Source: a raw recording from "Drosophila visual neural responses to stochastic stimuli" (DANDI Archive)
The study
The authors alter ion channel expression in single cell types of the fly's motion-detection circuit and ask how the timing of excitatory and inhibitory inputs sets speed tuning. Mi1 is a medulla neuron that excites T4, the direction-selective cell for light edges.

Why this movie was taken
It is one of many recordings of Mi1 activity during visual stimulation, from control flies and flies with altered channel expression; it was not chosen for what it shows and may be uneventful. This female overexpresses the potassium channel slowpoke in Mi1. Mi1 neurons in the optic lobe of the living fly express GCaMP6f (brighter when calcium rises), imaged by two-photon at 930 nm. One greyscale panel; 195 frames, 0 to 59.69 s, about 0.31 s apart, each averaging 4 raw frames, so faster changes are blurred. Times assume the stated 13 Hz (the series header says 3 Hz, taken as an error). Contrast is fixed; smoothing is 1 px; no bleaching correction. Frames appear already motion-corrected, so black margins and jumps can occur. Horizontal stripes or uniform flicker are probably stray stimulus light. The stimulus in this clip, its timing and the scale are not recorded; orientation may be rotated or mirrored.

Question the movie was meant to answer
Does Mi1 fluorescence change over time during the visual-stimulus session, and if so, where and with what time course?

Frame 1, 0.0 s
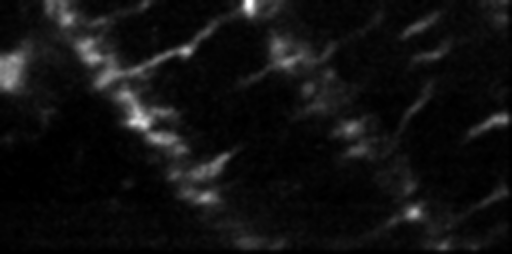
Mi1 neurons repeat across the fly's medulla, one per column, so each samples one point of the visual field. In other work, a light increment depolarises Mi1, partly by lifting glutamatergic inhibition from the lamina cell L1, with GABA receptors also contributing (PMC6845231); calcium enters, and its cholinergic terminals in the deep medulla (M9/10) excite T4 dendrites (PMC5413067). Its arbors branch at M1, M5 and M9/10, joined by a thin axon.

That layering shows here: a chain of compact arbors forms one band, a patchier band runs roughly parallel, and thin axons cross the layers, one of them connecting a varicosity to the first band. The patchier band is probably M5; the first could be M9/10 or M1. The large round profile beyond it may be a cell body, which would favour M1, but one frame cannot settle this.

Slowpoke is a calcium-activated potassium channel. Extra copies should hasten repolarisation and perhaps shorten or shrink Mi1's response, altering the timing of excitation onto T4; without a control, this movie cannot test that.

For now, GCaMP6f outlines arbors and axons at uneven brightness. This may reflect calcium, expression or how much of each neurite lies in the plane, so whether any column is active is still unknown.

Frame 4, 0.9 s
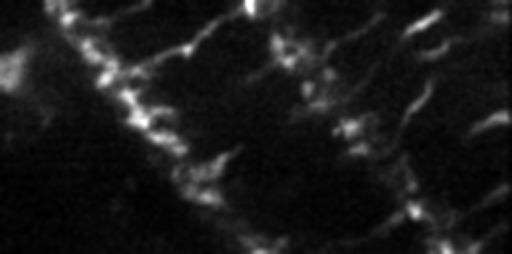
Mi1 calcium probably rises in many columns at once, just after the display brightens. Stray light in the dark tissue jumps about fourfold by 0.3 s, while the neurites are still unchanged; by 0.6 s arbors of both bands and the axon pieces beyond the patchier one brighten, and they stay bright at 0.9 s. With that stray light subtracted, the first band has gained about a third, the middle of the patchier band about 70%, and the axon pieces beyond it have doubled, while the large round profile is unchanged. That pattern fits depolarisation opening calcium channels in the neurites, as a light increment across many columns would cause in an ON cell.

The tissue also moves slightly in depth: a neighbouring arbor becomes compact, the axon's join with the first band is redrawn, and fine processes appear in the patchier band. A shift could change single branches this much, but a gain shared by both bands, without one in the round profile, is hard to explain by movement alone. A later fall toward baseline with the same outlines would strengthen this.

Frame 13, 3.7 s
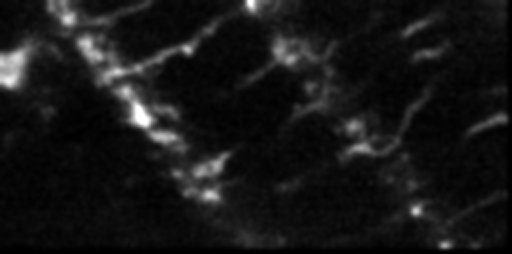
Mi1 neurites probably hold raised calcium through most of this interval, with the brain moving in depth on top. The M1-side arbors stay about a quarter to a third above their level at 0.0 s up to 3.7 s. The middle of the patchier band stays raised too, easing from its peak near 2 s, and the axon pieces beyond it lose their gain sooner. Stray light varies from frame to frame throughout, so the fly is probably watching a display whose brightness keeps changing, which would keep driving an ON cell.

Movement redraws the details. The axon joining the first band weakens and blurs at 3.1 s and is sharp at 3.7 s; by then the large round profile is about a half brighter and another axon can be followed into an arbor of the patchier band. Part of the axons' dimming may therefore be a change of plane.

The movement also exposes anatomy. A faint process reaches from the round profile toward the first band, as expected of a cell body giving off its neurite. That favours M1 for the first band and M5 for the second, with axons continuing toward M9/10, where Mi1 contacts T4.

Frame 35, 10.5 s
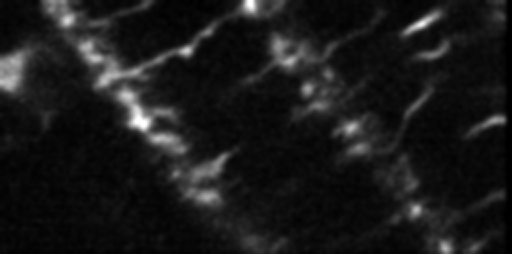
Mi1 neurites lose calcium, stay low for about 4 s and then regain it in a step, probably in time with the visual display. The fall begins near 4.5 s and is complete by about 6 s; the rise starts near 9.5 s and is full by 10.2 s. Between low and high levels at matching outlines, M1 arbors differ by about a quarter, the middle of M5 by about three quarters and the axons beyond it by about half, while the cell body barely differs. Movement or bleaching would not produce that pattern.

From about 4.5 to 9.5 s the stray light carries fine, regular stripes and a nearly constant mean, as a steadily lit display would if refreshed faster than each image is scanned. Before and after, it varies from frame to frame around much the same mean. Mi1 therefore seems raised while brightness fluctuates and lowered while it is held steady, although very fast flicker is another reading of the stripes. In other work Mi1 depolarises to light increments, so repeated increments in a fluctuating display would fit.

The brain still moves: the cell body varies from frame to frame, and outlines blur at 4.9 s, but the low phase long outlasts that blur.

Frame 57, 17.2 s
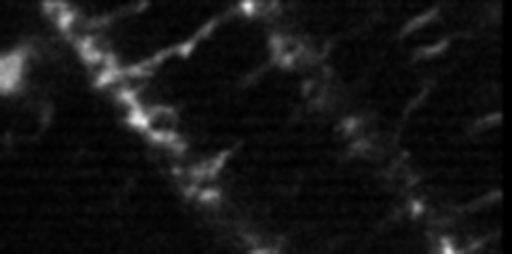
Mi1 neurites hold high calcium for about 4 s after 10.5 s and then lose it quickly, again as the display's light changes. M1, M5 and the axons beyond stay raised to 14.5 s. M5 and the axons then drop by about a third within 0.6 s, and by 16.0 s the middle of M5 and those axons are near half their level at 13.8 s, with M1 down by about a fifth. The cell body stays the same and outlines at 13.8 and 16.0 s match closely, which argues against bleaching, a general loss of signal or movement.

The first drop takes a few tenths of a second, compatible with GCaMP6f decay after calcium entry stops, so Mi1 probably repolarises together across columns. Fine striping of the stray light returns at about 14.7 s, with its mean unchanged and its frame-to-frame variation gone. This repeats the pattern of 4.5 s: calcium falls when the fluctuating display gives way to what is probably a steady one.

By 17.2 s a small depth shift has opened a ring beside the brightest M1 arbor and dimmed the soma, so the last slight dimming is less certain. Slowpoke's contribution cannot be judged here.

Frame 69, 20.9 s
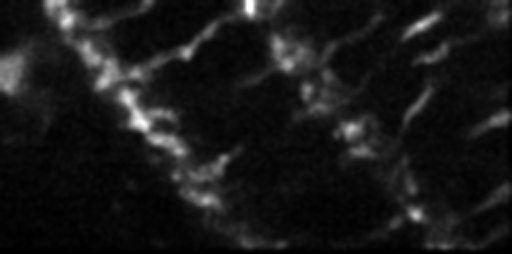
Mi1 neurites take up calcium again in a step, as the stray light changes from striped to fluctuating. M5 arbors and the axons beyond them stay dim through 19.1 s, begin to brighten at about 19.4 s, and are clearly raised by 19.7 to 20.3 s. Movement alone explains this poorly: at 20.3 s the thin axon runs into its M5 arbor much as it did at 17.8 s, yet the middle of M5 is about 75% brighter and M1 about 15%, while the cell body is within about 6%. This suggests renewed depolarisation across several columns.

The last frames are less secure, because from 20.6 s the soma is about a third dimmer and tissue comes into view at the margins, so the brain has shifted again.

Earlier rises came near 0.6 and 9.5 s, and falls near 4.5 and 14.6 s, each beside a change in the stray light. A display alternating about 5 s of fluctuating brightness with about 5 s of steady light would explain this. Mean stray light is similar in both states, so Mi1 seems to follow changes in brightness more than the average. Another fall near 24.5 s would support it.

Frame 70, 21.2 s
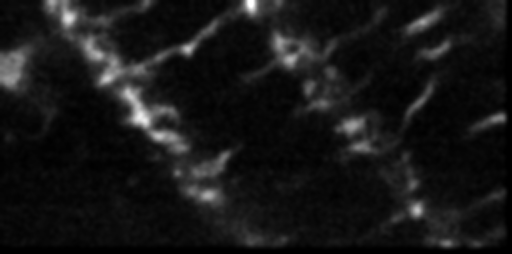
Movement of the brain through the focal plane probably accounts for most of this 0.3 s change, with no clear new calcium event in Mi1. The axon joining M1 to the next layer becomes thinner and sharper, while parts of several M1 arbors, including the fine loop beside the brightest one, dim. Calcium leaving the arbors would not sharpen an axon, and the margins move at the same moment. The cell body's edge sharpens slightly but its signal does not recover, staying about a third below 20.3 s, so a lasting change of depth is likely.

M1, the middle of M5 and the axons beyond are about a tenth to a sixth dimmer than at 20.9 s, but M5 is still nearly twice its level at 19.1 s, so the calcium rise that began near 19.4 s probably persists. One frame is too short to separate a held depolarisation from slow GCaMP6f decay.

The faint curved process below the cell body, clearer between about 12 and 20 s, is still just visible. It may be a neurite or the edge of a neighbouring cell; it cannot be followed to an arbor.

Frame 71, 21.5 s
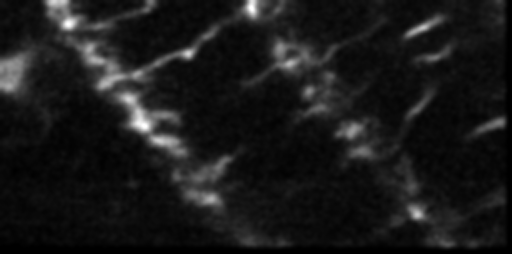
Brain movement through the focal plane probably still dominates, with no separate calcium event in Mi1. The tissue shifts slightly as a whole, and the axon joining M1 to M5 becomes thinner and sharper where it enters its M1 arbor, while the loop beside the brightest M1 arbor flattens. Changes in calcium would alter the brightness of these neurites without redrawing their paths.

Several M5 arbors look slightly dimmer, but the axons beyond them do not change together: one sharpens while another weakens. This is too mixed to show that the rise begun near 19.7 s is ending.

The new plane shows one Mi1 axon running almost unbroken from its M1 arbor, through a varicosity, to the M5 layer. A neighbouring axon also meets its M1 arbor more clearly, as expected of cells repeated column by column. The faint process below the cell body has nearly faded, so its identity stays open.

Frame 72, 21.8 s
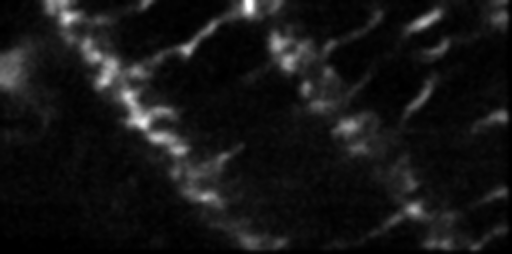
The brain probably makes another, larger movement through the focal plane here, and no separate calcium event in Mi1 can be resolved. Within 0.3 s the stretch of axon between the varicosity and M1 fades while the varicosity itself stays visible. The cell body dims and blurs, the loop beside the brightest M1 arbor curves open again, and an axon appears leading into a lower M5 arbor. Softer soma signal, the returning loop and new tissue at the margins recall 20.9 s, so the brain may be moving back and forth, perhaps with the fly's own muscle contractions.

The upper M5 arbors look fuller and somewhat brighter, but their branches are also redrawn, so added calcium cannot be separated from more arbor in the plane. At least nothing shows the rise begun near 19.7 s ending.

The 21.5 s note was too sure of the axon's M1 partner: the piece it seemed to enter now lines up with the M1 band, and the axon leads to a small separate branch, so the two may only have overlapped.

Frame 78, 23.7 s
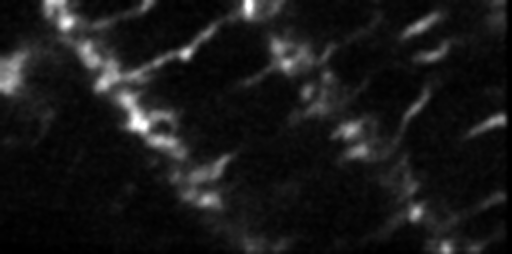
Mi1 calcium probably stays raised across M1, M5 and the axons beyond, while the brain keeps moving back and forth through the focal plane. From 22.2 to 22.8 s the axon runs into M1 and the cell body is fairly bright; at 23.1 to 23.4 s both soften while the axon entering the lower M5 arbor reappears, and at 23.7 s the pattern reverses again. The 20.9 and 21.8 s frames fit the same kind of shift, so it recurs every one to two seconds, without a strict rhythm. Muscle contraction or a pulsing organ could drive it, but faster motion would be hidden by this sampling.

At closely matching outlines, M1, M5 and the outer axons at 23.7 s are all within about 5% of 22.5 s, so the calcium rise from about 19.4 s is maintained. Stray light still fluctuates from frame to frame, so the drive to Mi1 probably continues.

The 21.8 s note doubted the axon's link to M1 too strongly: the contact returns repeatedly, so the small separate branch may be a side twig near M1, though overlap is still possible.

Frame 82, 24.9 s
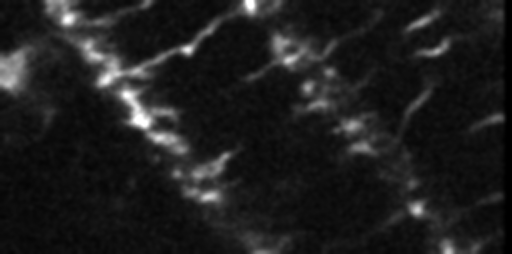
The light reaching the fly probably changes here, while Mi1 neurites are still at their raised level. At 24.6 s the background roughly doubles, even where no Mi1 neurites lie, and stays evenly bright at 24.9 s. Unlike the striped periods of 4.5 to 9.5 s and 14.7 to 19.5 s, it now shows neither regular stripes nor frame-to-frame fluctuation, so this is a new state: probably a steadily bright display. It begins about 5 s after the previous change, when the next switch was due.

The neurites do not follow together. The brightest M1 arbor gains up to a tenth at 24.6 s with the background subtracted, which could be a brief ON response, while at 24.9 s the lower M5 arbor is weaker and the middle of M5 holds. The axons change shape, so a depth shift may explain this as well as early calcium loss. If Mi1 follows changes in brightness more than its level, M1 and M5 should now dim although the light stays bright.

The axon entering M1 stays sharp throughout, so movement is smaller here than at 23.4 s.

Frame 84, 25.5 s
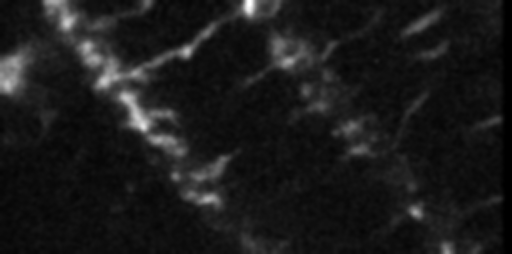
Mi1 neurites lose calcium across many columns within about 0.6 s, although the background light stays bright. The brain shifts briefly at 25.2 s, blurring the axon's entry into M1, but by 25.5 s that axon and most arbor outlines are back close to their 24.9 s form. By then M1 is down by about a fifth and M5's middle and the axons beyond it by nearly two fifths. The cell body changes by only about 6%, which argues against bleaching or a general loss of light. Small depth differences remain, since one axon beyond M5 looks broader.

The speed fits GCaMP6f decay after calcium entry stops, so Mi1 probably repolarises. Falls at about 4.5 and 14.6 s also came when the fluctuating stray light gave way to a steady state, there a striped one and here an even, brighter one. What the three share is the end of changing brightness, not a fall in light. An ON cell that adapts to steady light would behave this way, though this movie cannot say whether the adaptation lies in Mi1 or in its inputs.

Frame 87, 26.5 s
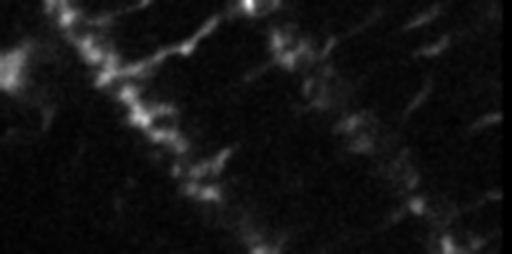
Mi1 neurites remain in the low-calcium state, and the display light is probably going off. Across 25.8 and 26.2 s the middle M5 arbors stay low while the brightest M1 arbor holds its signal and the axon stays joined to M1. At 26.5 s M1 arbors, several M5 arbors and most axons beyond them dim a little further together.

That last step is insecure as calcium loss. The brain shifts: the axon's entry into M1 softens, the brightest arbor breaks into beads, the cell body dims by about a fifth, and another M1 arbor brightens at the margin as more of it comes into view.

In the same frame the stray light, evenly bright for about 2 s, drops by almost half, as if it ended partway through the averaged exposure. Mi1 was already low before this, so the earlier loss was not a response to darkening. A recovery near 29 s would mean the 5 s rhythm continues without the display; its absence would tie the rhythm to the light.

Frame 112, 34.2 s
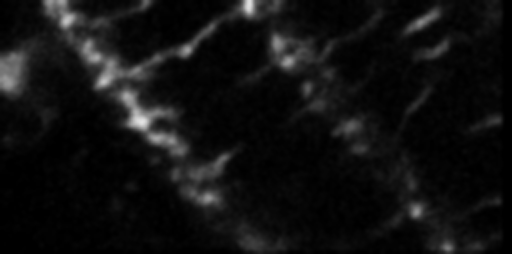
Mi1 stays in its low-calcium state, and the regular rhythm stops once the stray light is gone. From 26.8 s the background is dark and shows no stripes or fluctuation, so the display is probably off. Neurites recover from the displaced 26.5 s frame by 27.7 s, but at matching outlines M1 and the middle of M5 are no brighter than at 25.5 to 26.2 s, and the outer axons only slightly so. The full step seen near 9.5 and 19.5 s does not return by 29 or 30 s. This ties the earlier cycle to the display instead of to an internal rhythm.

A slower change remains. The middle of M5 and the axons beyond dim further to a low near 32 s and are back near or a little above their 27.7 s level by 34.2 s, with the upper M5 arbor ending higher. M1 stays nearly flat. Blurring at 32.0 and 32.3 s adds to the dip, but M1 outlines at 31.7 s match those at 27.7 s while M5 is dimmer and the axons are down by over a third, so some real calcium loss in the deeper neurites is likely. With no light to drive it, this drift may reflect the excitability of Mi1 or its inputs.

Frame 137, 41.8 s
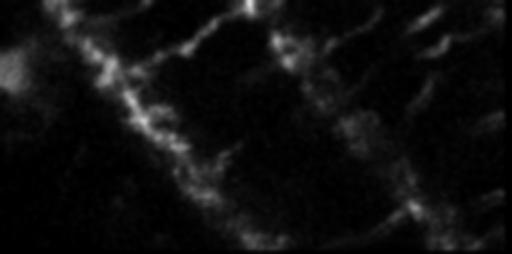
Mi1 neurites probably gain calcium for a few seconds and lose it again without any visible change in the display's light. M5 arbors are still weak at 35.4 s, brighten by 36.6 s with most axons beyond them, stay raised at 38.2 s and are dimmer by 39.4 to 40.6 s. From 35.4 to 38.2 s the middle of M5 gains about half, the upper M5 arbor and the axons about a third, and M1 about 15%. Outlines at 35.4, 38.2 and 40.6 s are very similar and the cell body changes less than M5, which favours brief depolarisation across several columns over movement or bleaching.

The background stays dark throughout, so a response to the display is unlikely. Spontaneous input, the fly's behaviour or neuromodulation could raise Mi1 activity in darkness, but nothing here reports them. The rise is also slower than the steps near 9.5 and 19.5 s, taking 2 to 3 s to build.

At 41.8 s a depth shift dominates: the axon's entry into M1 breaks up, the soma softens and the axon into the lower M5 arbor returns, as at 23.1 to 23.4 s. The dimming of M1 there cannot be read as calcium loss.

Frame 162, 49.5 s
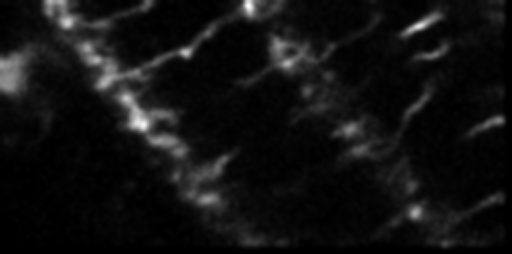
Mi1 calcium stays low at M5 for several seconds in the dark, and a gradual rise then begins across both layers at about 48 s. By 43.1 s the tissue has largely returned from the 41.8 s shift, yet M5 arbors remain weak until about 47.5 s, as they were at 39.4 to 40.6 s. Such a long quiet phase differs from the 5 s alternation seen while the display was lit, as expected if that rhythm came from the stimulus.

From about 48 s the middle of M5 and the axons beyond brighten, and by 49.5 s they are roughly a third above their 48.3 s level with similar outlines and a steady cell body. M1 had already gained about a tenth by 48.3 to 48.6 s, though the cell body brightened then as well. Some axons are also sharper and the axon into M1 more continuous, so a plane shift contributes, but a shared gain in M5 and axons without one in the soma favours some calcium entry. The background remains dark.

The new plane also shows a thin process on the M1 side of the upper M5 arbor, roughly in line with the axon beyond it, as expected if one Mi1 axon passes through M5 toward M9/10.

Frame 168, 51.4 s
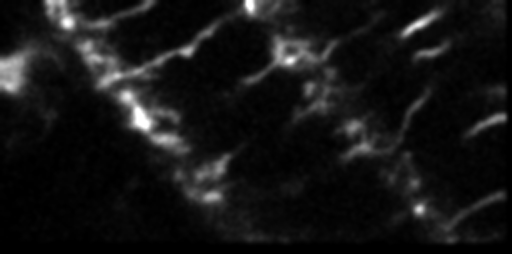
Mi1 calcium probably keeps rising across several columns, while a slow drift of the brain exaggerates it. Between 49.5 and 51.4 s the brightest M1 arbor gains about a quarter, but it is not alone: most of the other M1 arbors gain roughly a tenth to a third, and the upper and middle M5 arbors and the axons beyond gain a fifth to two fifths. A small bright feature would depolarise one column; a gain spread over the field suggests a shared increase in excitability or input. The background stays dark, so the display is an unlikely cause.

The drift is real too. The cell body brightens by about a third, the brightest arbor's outline narrows and the fine loop beside it thins, and M5 processes sharpen. The size of the calcium rise is therefore uncertain until the tissue returns to an earlier plane.

The drift strengthens the anatomical reading: the thin process now joins the upper M5 arbor, with an axon leaving opposite, as expected of an Mi1 axon branching as it passes through M5.

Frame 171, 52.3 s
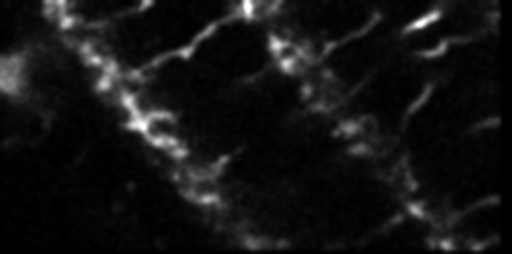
Mi1 neurites keep most of their raised calcium while the brain shifts through the focal plane, mostly between 51.7 and 52.0 s. The cell body dims by about a third, the axon's join with M1 breaks into a bead just short of the arbors, and the axon into the lower M5 arbor appears, much as at 41.8 s. The brightest M1 arbor loses its compact mass as its branches and loop open out, so that part of its earlier gain followed the plane.

The upper M5 arbor and the axons beyond M5 taken together lose almost nothing. In this plane they can be compared with the quiet period of 40 to 47 s at similar outlines: M1 is about a sixth brighter, M5 a third to a half, and the outer axons about two thirds, against a tenth for the cell body. The rise that began near 48 s is therefore mostly real and shared across columns, even though single axons lengthen or fade as the tissue moves.

The process on the M1 side of the upper M5 arbor fades, while the lower M5 arbor now has axon pieces on both sides. They probably belong to one Mi1 axon passing through M5, though neighbouring columns could overlap.

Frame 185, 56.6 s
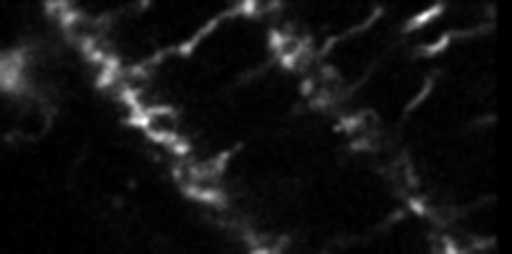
Mi1 calcium shows no clear new event for about 4 s, but M5 and the axons beyond it remain above the quiet level of 40 to 47 s. Brain movement shapes the details. At 54.5 s the M1 and M5 arbors dim and smear together while axons beyond M5 look doubled, which means the tissue moved during the averaged exposure; the outlines are back by 55.1 s, so this is not a calcium dip. The axon's entry into M1 joins up through 55.1 and 56.0 s, then breaks again at 56.6 s as the cell body softens, returning to nearly the 52.3 s plane. The outer axons dim near 55.7 s and return by 56.6 s while M1 is steady, so that dip probably follows the plane.

Comparing 52.3 and 56.6 s, M1, the middle of M5 and the outer axons have similar signal, with the upper M5 arbor about a tenth dimmer. The rise that began near 48 s has therefore eased only a little, still in darkness, though brief responses could be hidden by movement.

The curved process below the cell body is now clearer than at 21.2 s. Its return suggests real anatomy, perhaps a neurite or the rim of a neighbouring cell, but it still cannot be traced to an arbor.

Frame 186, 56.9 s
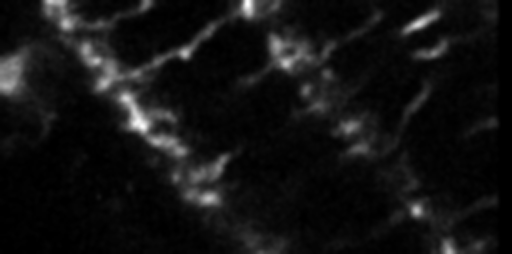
The brain probably moves back through the focal plane within this 0.3 s, and Mi1 shows no calcium event that can be separated from it. The axon's broken entry into M1 becomes continuous, the cell body sharpens and brightens by about a fifth, and the brightest M1 arbor gathers into a compact mass while its loop and several neighbouring arbors dim. Axons beyond M5 also disagree: one extends further toward the M5 layer while others weaken. This partly reverses the 51.7 to 52.0 s shift. M1 as a whole and the upper and middle M5 arbors change by only about 2%, so the raised level at M5 carries over from 56.6 s.

The returning plane supports the columnar layout. A second axon now runs clearly into its own M1 arbor, and the thin process on the M1 side of the upper M5 arbor is back, as expected if each Mi1 axon passes through M5. The curved process below the cell body fades again, so it probably lies at a slightly different depth and its identity remains open.

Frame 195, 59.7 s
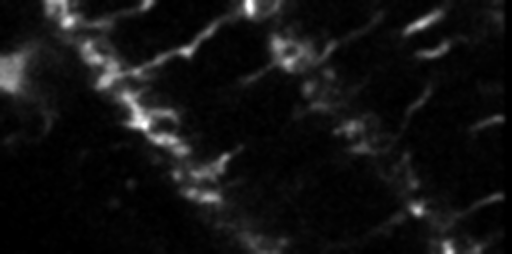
Mi1 calcium probably eases slightly at M5 in these last 3 s, with brain movement still governing the details. Outlines smear at 59.1 and 59.4 s and recover by 59.7 s, so the dimming of single arbors there is not a separate calcium dip. Compared with 56.9 s, the middle M5 arbors end about a fifth dimmer and the upper one about a tenth, while M1 is unchanged, and two axons beyond M5 are brighter while another is weaker.

The loop beside the brightest M1 arbor opens while the axon's entry into M1 stays continuous and the soma stays bright. These features had mostly alternated, so the brain probably tilts or slides as well as moving in depth. The curved process below the soma also returns, so the 56.9 s depth explanation was too simple.

Over the session, the best-supported calcium changes are the steps shared across columns in the first 26 s: up near 0.6, 9.5 and 19.5 s, down near 4.5, 14.6 and 25 s, each beside a change in the stray display light. After the light ended, slower rises near 36 and 48 s came in darkness. What the display showed is not recorded, and slowpoke's effect cannot be judged from one fly.

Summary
Mi1 neurons repeat column by column across the medulla. In other work, light increments depolarise them, and their output near M9/10 excites T4. Here a soma and its faint process suggest the first band is M1 and the patchier one M5, with axons continuing inward; this assignment is probable, not proven.

For the first 26 s, Mi1 calcium switched between high and low about every 5 s, together across columns. It was raised from 0.6 to 4.5, 9.5 to 14.5 and 19.5 to 25 s, while stray light varied from frame to frame, and low from about 6 to 9.3 and 15 to 19 s, while that light was finely striped with a steady mean. Calcium also fell at 25 s under an even, bright light lasting about 2 s. The stray light ended near 26.5 s and the rhythm stopped. In the dark, M5 and the axons beyond it dipped near 32 s, rose from 36 to 39 s, and rose again from 48 s, staying partly raised to the end.

The brain repeatedly moved in depth or tilted, notably at 3.7, 21.8, 41.8, 52.0 and 56.6 s, which accounts for many smaller changes, including part of the gain near 51 s. Slowpoke's effect cannot be judged from one fly.

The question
Yes. Mi1 fluorescence changes, and its steps follow the stray display light. At matching outlines the high phases exceed the low ones by about 10 to 25% in M1, by three quarters to a doubling in the middle of M5 and by about 50 to 70% in the axons beyond, while the soma stays within about 10%. Each step takes roughly 0.5 to 1.5 s. Two other slowpoke flies and two control flies show the same alternation, with dimmer neurites in the striped periods, so these steps are very probably visual responses. The stimulus itself is not recorded; the stripes probably mark a steady display between periods of changing brightness. The later rises, at 36 and 48 s, came without stray light and are probably not responses to the display.

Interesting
1. Mi1 seems to follow changes in brightness, not average brightness. Mean stray light was similar in fluctuating and striped periods, and calcium fell while an even, brighter light was on. Confidence is high that calcium follows the light's state, moderate on this meaning, because very fast flicker could also make stripes. Recording the display's luminance beside the calcium signal would settle it.

2. M5 and the axons beyond it changed more than M1. Calcium channels or inputs may differ between layers, or M1 may carry a higher resting signal, so M1 may poorly report the signal reaching T4. Confidence is moderate that the difference is real, since it recurs in three high phases at matching outlines. Imaging with a calcium-insensitive red marker would test the cause.

3. Calcium also rose for seconds in the dark, shared across columns. A control fly showed large multi-second rises in a similar dark period, so slowpoke need not be the cause. Behavioural state or neuromodulation may set Mi1 excitability. Confidence is moderate for the 36 s rise and for the sustained part of the 48 s rise, low on cause. Recording in darkness while tracking the fly's movements would test this.

